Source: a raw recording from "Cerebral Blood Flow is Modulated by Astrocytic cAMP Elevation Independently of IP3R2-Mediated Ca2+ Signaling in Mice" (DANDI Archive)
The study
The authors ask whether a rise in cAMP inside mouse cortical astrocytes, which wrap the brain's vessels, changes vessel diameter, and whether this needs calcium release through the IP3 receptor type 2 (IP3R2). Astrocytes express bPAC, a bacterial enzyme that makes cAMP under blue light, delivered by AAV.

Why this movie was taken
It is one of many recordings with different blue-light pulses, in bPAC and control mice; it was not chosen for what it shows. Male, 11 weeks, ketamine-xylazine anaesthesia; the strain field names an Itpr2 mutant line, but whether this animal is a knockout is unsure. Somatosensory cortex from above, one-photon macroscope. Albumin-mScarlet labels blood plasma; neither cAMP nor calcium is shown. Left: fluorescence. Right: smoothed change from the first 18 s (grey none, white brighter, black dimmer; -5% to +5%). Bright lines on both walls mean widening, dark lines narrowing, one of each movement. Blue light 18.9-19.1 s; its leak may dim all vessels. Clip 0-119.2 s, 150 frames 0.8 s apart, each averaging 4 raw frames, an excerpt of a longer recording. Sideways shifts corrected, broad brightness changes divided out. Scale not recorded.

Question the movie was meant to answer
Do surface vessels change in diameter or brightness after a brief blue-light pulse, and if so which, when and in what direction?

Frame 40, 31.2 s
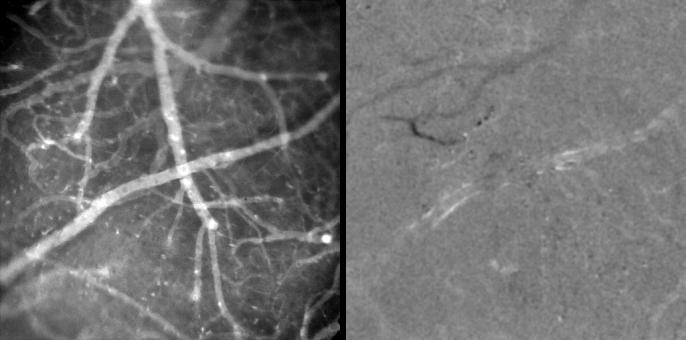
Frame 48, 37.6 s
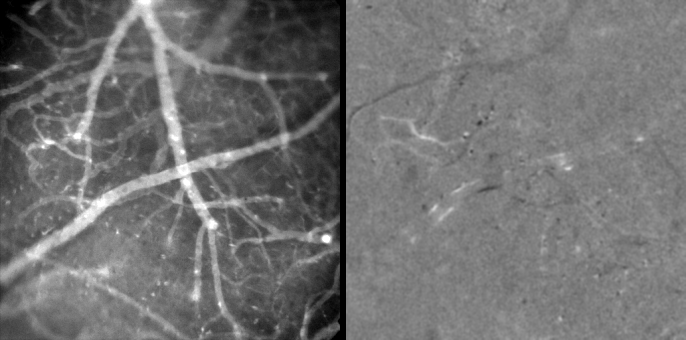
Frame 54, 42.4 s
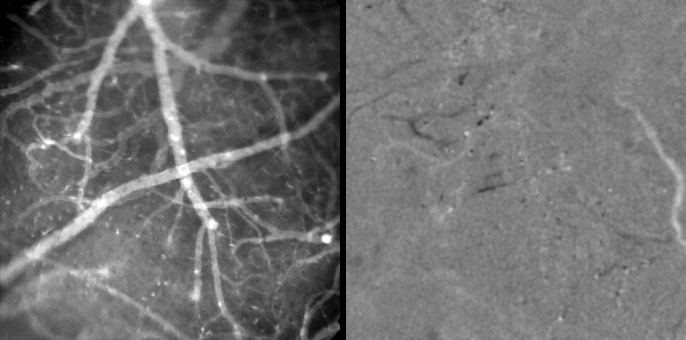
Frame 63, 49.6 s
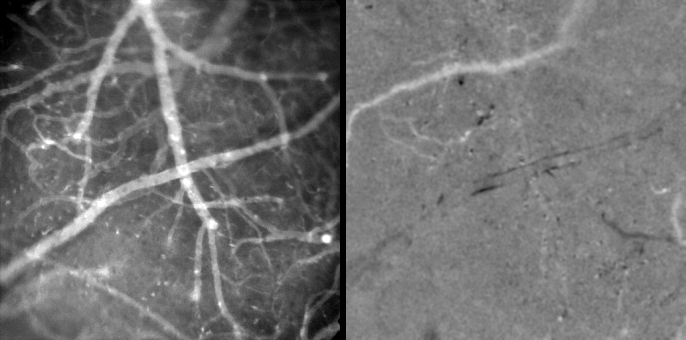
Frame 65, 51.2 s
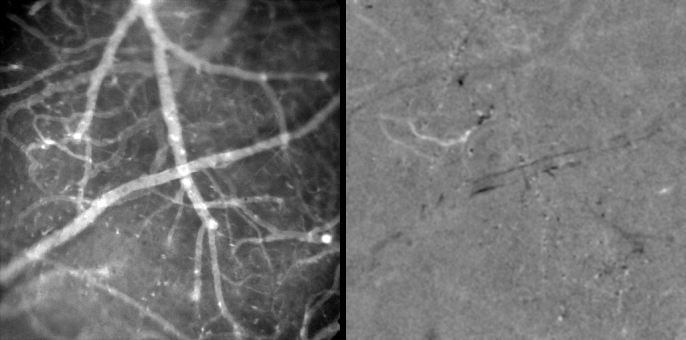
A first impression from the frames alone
Probable artery widens briefly after the pulse, then stays narrowed for over a minute while the trunk hardly changes. Seen: paired bright wall lines from about 29 s, strongest near 33.6 s, fade by about 42 s. Paired dark lines spread from about 46 s and persist, unevenly, to the end. My notes measured about +3%, then up to -6%, against about 1% resting fluctuation. Inference: smooth muscle relaxed, then over-tightened. A long undershoot after a 0.2 s pulse would mean astrocyte cAMP has two opposing vascular effects or triggers a rebound. One trial, an 18 s baseline and possible vasomotion leave this open.

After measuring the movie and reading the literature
Brain artery widens slightly, then settles narrower
In one recording, a surface artery of a mouse brain widened by about 2% some 15 seconds after a brief blue flash meant to raise cAMP in astrocytes and then stayed about 3% narrower, but the artery's resting width differs by more than that between two recordings, so it is not shown that the flash caused the narrowing.

What could not be tested comes first. This is one vessel and one pulse. There were no repeats, no sham trials and no light-free stretch longer than 18 s, and the order of the recordings is unknown. Cause is therefore inferred throughout.

The first reader's description is right in kind. The oblique pial vessel, probably an artery by its calibre and tone changes, widened by about 2% at 32-36 s and was then about 3-4% narrower, lowest -5.5% at 87 s. All 32 segments were narrower at 64-90 s, with both walls inward in 97%. Movement, focus, brightness and threshold do not explain it. The trunk lost 1.1%, so a small part may be generic. The early widening is less secure than it looks: in a fixed window 9-17 s after the pulse it is only +0.68%, within what late pseudo-onsets give.

The most telling comparison is the same vessel with a 3 s pulse. It widened by 7.8% and came back to its own baseline without an undershoot, 0 of 32 segments narrower. But before that pulse it was already 7.5% narrower than the first 18 s here (6.9-8.8%), while the three larger neighbours differed by 0.7-1.5%. Its resting width thus changes by more than the 'undershoot'. The late phase may be the artery leaving an unusually wide start, with the excerpt's 18 s baseline making that look like an undershoot. I put this at about 60%.

The other reading has support. In a second bPAC recording with 200 ms, 4 of 7 vessels widened by 2.5-3.7% and then narrowed by 5-8% at 65 s, mostly recovering by 100 s. A third narrowed weakly, with large swings long after light. Two control recordings with 1 s light showed neither. The biphasic order is thus in 2 of 3 bPAC 200 ms movies and 0 of 2 controls; persistent narrowing after widening is in 1 of 3. The bPAC arteries in those two movies also swung by 1.8-1.9% before light, and the control vessels may be partly veins. I put a light-triggered biphasic response at about 25%.

The nearest paper opened is PMC10487464, a comparable preparation with a Gq opsin in which controls widened equally; light alone can dilate arterioles (PMC5290324). Undershoots lasting seconds follow whisker stimulation (PMC11785022). What would be new is only the minute-long narrowing after a bPAC pulse, and its cause is open. The source paper could not be found, so whether it plots this is unknown. Starting diameter should be compared between trials before an undershoot is named.

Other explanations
A. Light-triggered biphasic response (dilation then constriction or rebound), about 25%. For: same order in 2 of 3 bPAC 200 ms movies, 0 of 2 controls. Against: 0 undershoot in the same vessel after a 15 times longer pulse; trough 87 s without recovery here, 65 s with recovery in rec_16130170; rec_16130173 lacks the dilation. A lasting after-effect of the 200 ms pulse could itself have lowered the 3 s baseline if the 3 s recording came second; the order is not established.
B. Spontaneous vasomotion, arousal or pressure change for both phases, about 10-15% as the whole account; it overlaps the favoured account of the late phase. For: arteries of rec_16130170 and 16130173 already swing 1.8-1.9% before light, and rec_16130173 makes rises up to 3.6% at pseudo-onsets 40 s or more after light. Against: the large response of the same vessel to 3 s.
C. Direct light dilation without bPAC (naive mice, PMC5290324; controls in PMC10487464), below 10%. Against: 0 of 2 control movies with 1 s light show more than about 1% in well-measured vessels; one small branch reaches +2.6% at 24 s. Would not explain narrowing. The control vessels may not all be arteries.
D. Imaging artefact, below 5% for the whole pattern. Against: opposite wall movement, stable sharpness and core brightness, four width measures. Up to about 1% of the late loss may be of this kind.

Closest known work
Nearest opened: PMC10487464. Same: Alb-mScarlet, thinned skull, blue LED (3 s), pial arterioles, which are recognised partly by spontaneous diameter changes over 10 min. Differs: Gq opsin, awake mice; controls widened as much as opsin mice; mean diameter unchanged across the stimulation session. Left as new: only the late narrowing after a bPAC pulse, whose cause is unproven.
PMC5290324 (opened): light alone dilates arterioles in naive mice; arterioles also compared under ketamine-xylazine. Same: light-evoked widening. Differs: no bPAC; passages read describe no long narrowing.
PMC11785022 (opened): blood-volume undershoot 2-4 s after 0.1 s whisker stimulation, absent after ablation of type-I nNOS neurons. Same: undershoot after dilation. Differs: seconds, sensory stimulus.
PMC3681769 (opened): biphasic blood flow after basal-forebrain stimulation, kept in IP3R2 knockouts. Differs: cholinergic stimulus, laser Doppler.
PMC10106690 (review, opened): cautions that light itself dilates vessels.

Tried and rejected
Rejected as causes: lateral drift, defocus, plasma brightness change, saturation, duplicate frames, choice of width threshold. Averaging 4 frames and resizing cannot make opposite wall movements lasting tens of seconds (inference). Dividing out broad brightness could affect width slightly, which is why 1% is left as possible artefact. The excerpt matters most: it fixes an 18 s baseline, and that choice alone can turn a return to usual width into an 'undershoot'. A dose-following undershoot was rejected (0 in the 3 s movie). Pseudo-onset test: control vessels never reached +1.5% or -1.5%; bPAC vessels did, but late windows there overlap recovery, so it is not a clean light-free null. It found the main early widening no larger than chance in a fixed window. Control vessels were not accepted as proven arteries; 'main' of rec_16130176 shows changes of 1-2% shared with its branch, so small changes are detectable. The 5 px vessel of rec_16130176 was too noisy.

